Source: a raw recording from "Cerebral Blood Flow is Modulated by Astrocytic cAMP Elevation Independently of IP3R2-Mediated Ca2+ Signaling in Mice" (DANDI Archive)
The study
Astrocytes wrap the brain's blood vessels. The authors ask whether raising cAMP in mouse cortical astrocytes, using the blue-light-driven enzyme bPAC, changes vessel diameter, and whether calcium release through IP3R2 is needed.

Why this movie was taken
It is one of many recordings, from the comparison group for the bPAC mice; it was not chosen for what it shows and may be uneventful. Male, 12 weeks, ketamine-xylazine anaesthesia; the file lists an Itpr2 mutant strain, but the caption says only control. Somatosensory cortex from above, one-photon macroscope. Albumin-mScarlet labels plasma, so surface vessels are bright. Left: fluorescence. Right: smoothed change from the first 18 s (grey none, white brighter, black dimmer, ±5%). Bright lines on both walls mean widening, dark lines narrowing, one of each movement. Blue light 18.9-19.9 s; its leak can dim all vessels. The clip is an excerpt, 0-119.2 s, 150 frames, four raw frames averaged in each (0.8 s). Sideways shifts were corrected and broad brightness changes divided out, so neither can be judged; slow, even vessel brightening may be background bleaching. Scale not recorded; the view may be rotated or mirrored.

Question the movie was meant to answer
In a control mouse, does the width of any surface vessel change over the clip, and if so where, when and in which direction relative to the blue light?

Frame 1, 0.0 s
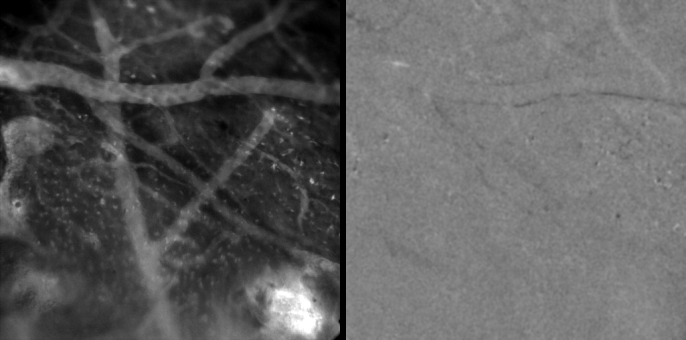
The living cortex is being perfused through its pial network, where arteries feed penetrating arterioles and veins collect the returning blood. Albumin-mScarlet fills the plasma, so the lumens stand out: a broad trunk crosses a long vessel that runs roughly perpendicular to it, with finer branches between. Arteries usually pass over veins, so the trunk may be an artery, but no marker confirms this. The small bright spots are probably vessels seen end-on or cells that have taken up albumin.

Smooth muscle sets arterial width. Contraction follows calcium and myosin activity, and relaxation lets blood pressure widen the lumen. Astrocyte endfeet wrap the vessels within the cortex and can release signals that shift this balance. The experiment asks whether cAMP made by bPAC in astrocytes does so. This control animal should show what light, anaesthesia and spontaneous vasomotion do without that drive.

Blue light is still about 19 s away, so the network is at rest. The change map is almost flat. A dark line follows mainly one wall of the trunk, which fits a slight displacement, or a small one-sided narrowing, better than constriction of both walls. A thin branch near the trunk is faintly brighter along its length, perhaps from a small fluctuation in width or plasma signal.

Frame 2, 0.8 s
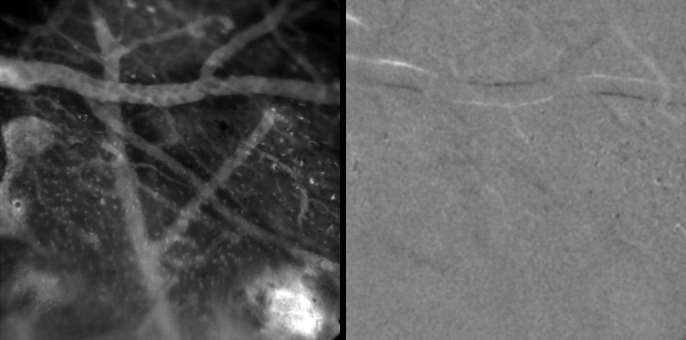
The trunk is flexing sideways rather than changing calibre, most likely as pressure inside it rises and falls. Along each stretch one wall brightens while the opposite wall darkens, and the sign alternates: the two outer segments move one way and the middle segment the other, deepening the trunk's existing bends. A rigid shift of the brain could not push neighbouring segments in opposite directions. A pressurised, tethered vessel that lengthens slightly would buckle like this, and the long vessel it crosses stays nearly flat in the change map, so the flexing strengthens the guess that the trunk is an artery without proving it.

The middle segment's outer wall was dark at 0.0 s and is now bright, which supports displacement over one-sided narrowing. Heartbeat or breathing, sampled unevenly by the 0.8 s averages, probably drives it. With blue light still 18 s away, this is baseline motion, and no vessel shows matched widening or narrowing.

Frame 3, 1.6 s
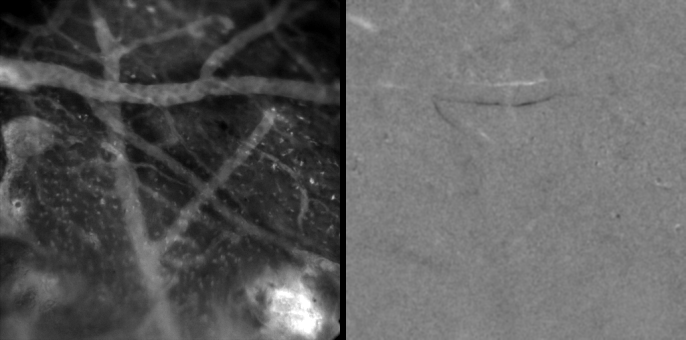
The trunk has swung back through its average position, as a pressurised, tethered vessel would when pressure inside it changes phase. Both walls of the middle segment have reversed sign: the wall that was dark is bright, and the opposite wall is dark. The outer segments' strong wall pairs have faded, and one leaves only a faint reversed trace, so the bends that deepened at 0.8 s have now flattened. This reversal within one 0.8 s step supports cyclic flexing driven by heartbeat or breathing, and argues against smooth muscle tone, which usually shifts over seconds.

The motion is not confined to the trunk. Where a vessel emerges beneath it and continues diagonally, one edge is dark, and farther along the opposite side is briefly bright. This vessel probably moved the same way as the middle segment, perhaps pulled by the trunk or by shared tissue, so flexing is weaker evidence that the trunk is an artery than I suggested. No vessel shows a matched change in width during this baseline.

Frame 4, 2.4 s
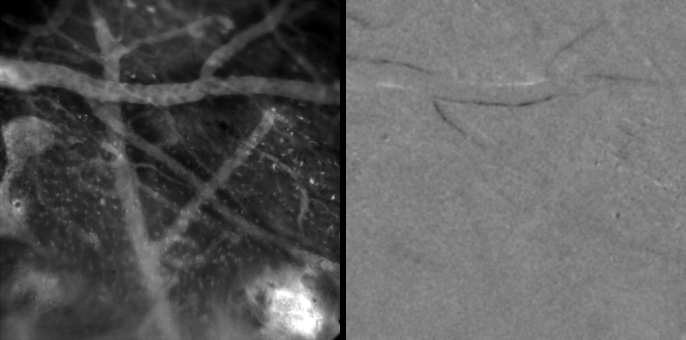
The trunk has gone past its average shape and is now straighter than usual, the opposite phase to 0.8 s, as if pressure had eased and the vessel had shortened slightly between its tethers. The middle segment still carries a bright wall opposite a dark one, while one outer segment now shows the reverse pair, so neighbouring stretches have moved in opposite directions and flattened the bends. At 1.6 s only the middle segment was clearly displaced, so the flattening I described then is complete only now.

The diagonal vessel's dark edge has lengthened, and a side branch joining the trunk and the other outer segment each darken along one wall, so the movement is shared with connected vessels or tissue. Dark edges now outweigh bright ones, which might mean slight passive narrowing at lower pressure, but no vessel darkens clearly along both walls. The middle segment held its sign across two averages, so slower pressure fluctuation, or heartbeat and breathing sampled unevenly, could be responsible.

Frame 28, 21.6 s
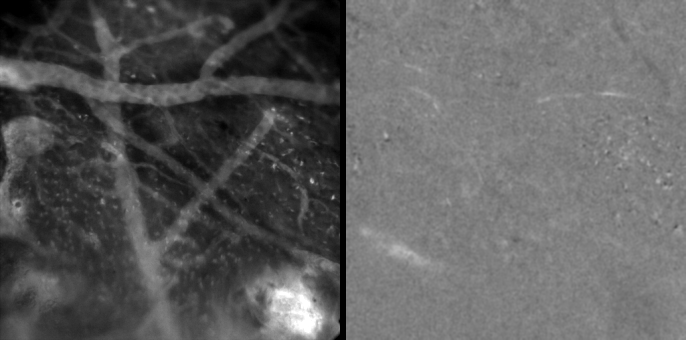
The surface network is keeping its calibre just under two seconds after the blue light ended. This matters because, in mice without any light-sensitive protein, blue light alone can lower smooth muscle calcium and dilate surface arterioles, also under ketamine-xylazine (PMC5290324). Here the trunk stays within about 1% of its baseline width. One outer segment measures about 1% wider, but it had reached nearly the same width just before the light, so this is not a response.

The trunk has gone on flexing before, during and after the light. Its middle and outer segments swing in opposition by up to about 3% of its width, in an apparent 2.7 s cycle that may be a faster rhythm sampled slowly. It is now near its average shape. The brief darkening of whole vessels during the light vanished with it, which fits light leak rather than plasma loss. The fine branch beside the long vessel brightened briefly near 7 and 11–12 s, so its plasma content or width varies without any light.

Two tissue changes began before the light. A diffuse elongated patch beside the long vessel started brightening at about 12 s and was clear by 15 s, perhaps deeper plasma or a tissue edge shifting in depth. Bright and dark specks near the oblique branch were also pairing up by about 15 s, suggesting slight local tissue displacement. Neither start can be blamed on the light, though a slower muscle response could still follow.

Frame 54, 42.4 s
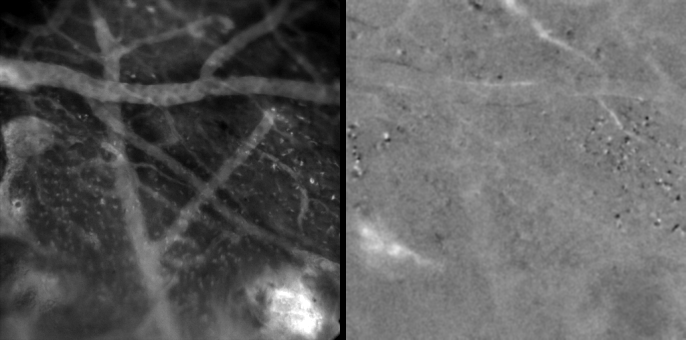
About 22 s after the blue light ended, the large surface vessels still hold their calibre, while plasma content or filling now fluctuates more strongly in the finest vessels. The trunk keeps flexing, and its middle segment again has one wall bright and the other dark, a pair that reversed between neighbouring averages. Beneath this motion, its middle and outer segments narrow and widen together by about 1% over roughly 8–15 s, as they already did before the light. That resembles spontaneous vasomotion, the slow rhythm near 0.1 Hz in which smooth muscle changes arterial diameter (PMC12096159), although such changes are near the limit of measurement here.

At about 26–27 s the fine branch beside the long vessel brightened, and a branching thin vessel crossing the trunk lit up along its length; both faded within about 2 s. The fine branch repeated this near 32, 38 and 41 s. A second thin vessel, crossing the trunk toward the tip of the oblique branch, brightened as a single line, peaked at about 41.6 s and is now fading. Passing red-cell-poor plasma would raise albumin signal this way. The fine branch had done the same before the light, more weakly, so the light need not be the cause.

The diffuse patch is brighter and broader than at 21.6 s, and the speck pairs are stronger, so the tissue is probably still shifting slowly, locally or in depth. Faint, even brightening inside larger vessels may be background bleaching.

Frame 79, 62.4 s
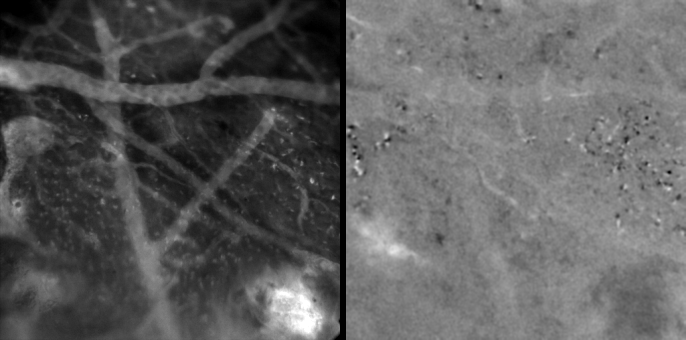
About 42 s after the blue light ended, the large vessels show no lasting change in calibre, but blood composition or filling has swung sharply across the fine network. At about 54–55 s the branching thin vessel crossing the trunk, the second crossing vessel and other thin vessels beyond the trunk all brightened, by up to 4–5%. In the same averages the stretch of the fine branch that crosses the long vessel darkened by about 4%. A similar burst followed at 60.8 s. The crossing stem then faded while outlying branches stayed bright, and only traces remain now.

Simultaneous brightening and darkening in neighbouring vessels argues against a change in overall plasma signal. The brightened lines grew no wider, so red-cell-poor plasma entering some branches while red-cell-rich blood entered another is the likeliest explanation; slight widening below the optical resolution, or small local changes of depth, cannot be excluded. The trunk's middle and outer segments were about 1–1.6% narrower at 53–54 s and had recovered by about 57 s. That is one of the trunk's slow fluctuations, and a fall in inflow may have helped to redistribute the cells, but this is a guess.

The trunk's wall pairs still reverse, leaving one short bright edge. Speck pairs are stronger, so slow local tissue shift probably continues. The outlying part of the diffuse patch has dimmed since the mid-40s, while its core has held its brightness.

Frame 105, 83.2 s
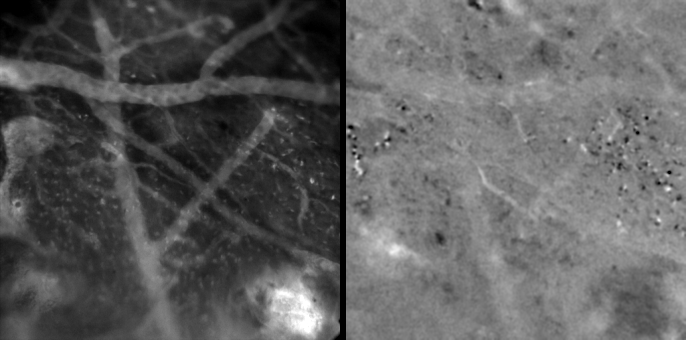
About 63 s after the blue light ended, the large surface vessels still keep their calibre, while the fine network has gone through repeated bursts of changed blood content. At 64 s, and again at about 75–78 s, the branching thin vessel crossing the trunk brightened strongly. The second crossing vessel joined the later burst. The stretch of the fine branch over the long vessel darkened at 64 and 75 s while its continuation brightened. Vessels that rise and fall together, with one stretch moving the opposite way, suggest a shared fluctuation in flow that sends red cells unevenly into different branches. Both vessels brightened more weakly at about 81 s and then faded over about 2 s; the crossing vessel is now a trace, while the fine branch remains brighter than at 62.4 s. Recurrence without steady progression argues against a lasting dilation.

The trunk briefly straightened, its three segments showing alternating opposite wall pairs, then returned near its average shape, leaving one short bright edge. The long vessel and oblique branch are slightly brighter inside without matched wall lines, so background bleaching is likelier than dilation. Speck pairs have kept strengthening, which fits a slow local drift of the tissue. The diffuse patch has split in behaviour: its outlying part is dimmer while its core is slightly brighter, which does not suggest a uniform depth drift.

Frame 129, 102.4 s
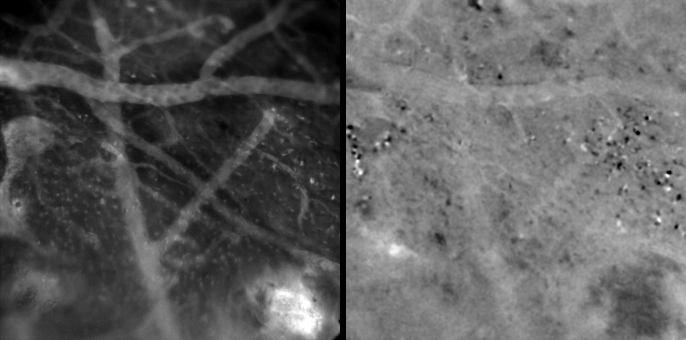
About 82 s after the blue light ended, the large surface vessels still hold their calibre and show no late response, and the fine network has quietened after one more burst. At about 88–89 s both thin vessels crossing the trunk brightened by roughly 3–4%, while the stretch of the fine branch over the long vessel darkened by about 3% and its continuation brightened. After that the swings became small. The fine branch was weakly bright again until about a second ago; it then faded first in its stretch farther from the long vessel and now matches its surroundings. Its brightness at 83.2 s was therefore not lasting dilation, and changing red-cell content remains the best explanation. The branching vessel keeps a trace.

The trunk is flexing as before: over the last 2.4 s its middle segment went one way, through its average shape, then the other way while the outer segments moved oppositely, and it has now crossed back toward the first side. The dark edge on the middle segment has no equal partner on the opposite wall, so it mainly marks displacement. The trunk is also about 0.5% narrower here, within its slow spontaneous fluctuation.

Speck pairs persist and have strengthened slightly, consistent with continuing small tissue displacement.

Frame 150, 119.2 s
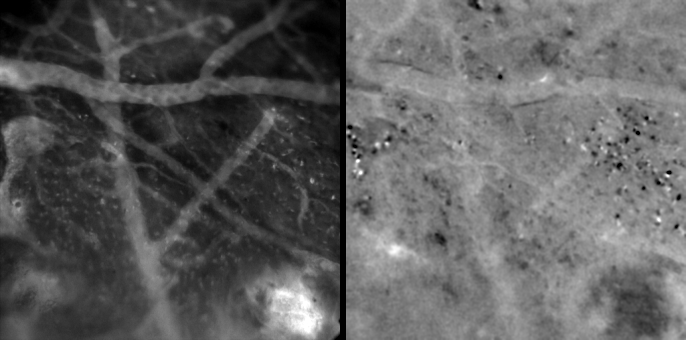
By the end of the clip, about 99 s after the blue light, no large surface vessel shows a lasting change in calibre along its length: the trunk, long vessel and oblique branch average within about 0.5% of baseline, and only the trunk's slow fluctuations of about 1% continue, including a brief narrowing near 103–104 s. One exception is unresolved. A short stretch of the trunk's outer segment has slowly come to measure about 1% narrower, and up to 4% at one spot, while the adjoining stretch has changed by about half a percent. The darkening there is broad along one wall, next to unusually bright plasma or tissue, so dimming or a change of depth is as likely as constriction.

The trunk is still flexing: its middle segment bowed outward, with one wall bright and the other dark, then came back to about its average position within 0.8 s, part of it slightly past, while the outer segments moved oppositely. The bright spot where a side branch joins the trunk persisted through both phases, so a small local shift at the junction is likelier than widening.

The bursts in the vessels crossing the trunk have ceased. The stretch of the fine branch over the long vessel brightened by about 2% near 117 s and largely faded; what remains bright is mainly its continuation across the long vessel and a neighbouring thin vessel, which again favours changing blood content over lasting dilation. The long vessel and oblique branch remain slightly bright inside without wall lines, probably from background bleaching.

In this control, light produced no visible dilation or constriction of the large vessels. Very small changes, and width changes in unresolved fine vessels, cannot be excluded.

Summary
Pial arteries feed cortical arterioles and veins drain them. Smooth muscle sets arterial width, which astrocyte endfeet may influence in the cortex. Here plasma albumin outlined a network whose large vessels kept their overall calibre. The trunk flexed throughout, its middle and outer segments swinging in opposition by up to about 3% of its width, before, during and after the light. Heartbeat or breathing, sampled slowly, probably drove this. Beneath it the trunk's middle and outer segments narrowed and widened together by about 1% over roughly 8–15 s, from the first seconds onward. This resembles spontaneous vasomotion (PMC12096159); the long vessel did not clearly share it, which supports the guess that the trunk is an artery.

The fine vessels were the most active. The fine branch beside the long vessel already fluctuated near 7 and 11–12 s. The branching vessel crossing the trunk joined it at about 26–27 s, and the strongest bursts came near 55, 61, 64, 75–78 and 88 s before subsiding. In most of these, one stretch of the fine branch darkened while other vessels brightened. Changing red-cell content is the likeliest cause.

A diffuse tissue patch began brightening at about 12 s, before the light, rose smoothly until about 35 s, and then crept up at its core while its outlying part dimmed after the mid-40s. Speck pairs were visible by about 15 s and strengthened steadily to the end.

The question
No large surface vessel widened or narrowed lastingly along its length before, during or after the light. Trunk segments, the long vessel and the oblique branch averaged within about 0.6% of baseline after the light, with brief swings up to about 1.6% that were similar beforehand. One short stretch of the trunk's outer segment slowly came to measure 1–4% narrower from about 30 s onward, but broad dimming along one wall makes constriction there unproven. Slow, even brightening inside large vessels may be bleaching.

Blue light alone can relax arteriolar smooth muscle and dilate surface arterioles in mice without light-sensitive proteins, above an energy threshold (PMC5290324). The surface vessels here showed no such dilation. The movie argues clearly against a large, sustained response, but not against changes below about 1% or in unresolved fine vessels. One control recording, with uncertain Itpr2 genotype, cannot establish the bPAC effect.

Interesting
First, the trunk's neighbouring segments move in opposite directions. This could reflect a pressurised vessel buckling between tethers. In other mouse experiments, heartbeat-driven wall motion moves cerebrospinal fluid around pial arteries (PMC6242982), so sideways flexing might too. I am confident of the local flexing, less so of its cause. Faster imaging with ECG, breathing and pressure records would test it.

Second, the fine network went through a bout of bursts, strongest 35–70 s after the light, in which connected vessels changed together and one stretch changed oppositely. The brightened lines grew no wider, which favours uneven red-cell distribution at branches; I am moderately sure, since width is near the optical limit. The weaker fluctuation before the light suggests a spontaneous process, but one recording cannot exclude a slow effect of light. Two-photon line scans of labelled red cells, with no-light runs, would separate flow, haematocrit, diameter and light.

Third, the tissue patch brightens over tens of seconds and stays bright at its core, while specks pair up elsewhere. Slow local tissue or depth displacement is plausible, with plasma leakage or pooling an alternative; confidence is low. The start before the light argues against light triggering it. Repeated z-stacks and a second structural label would distinguish these.

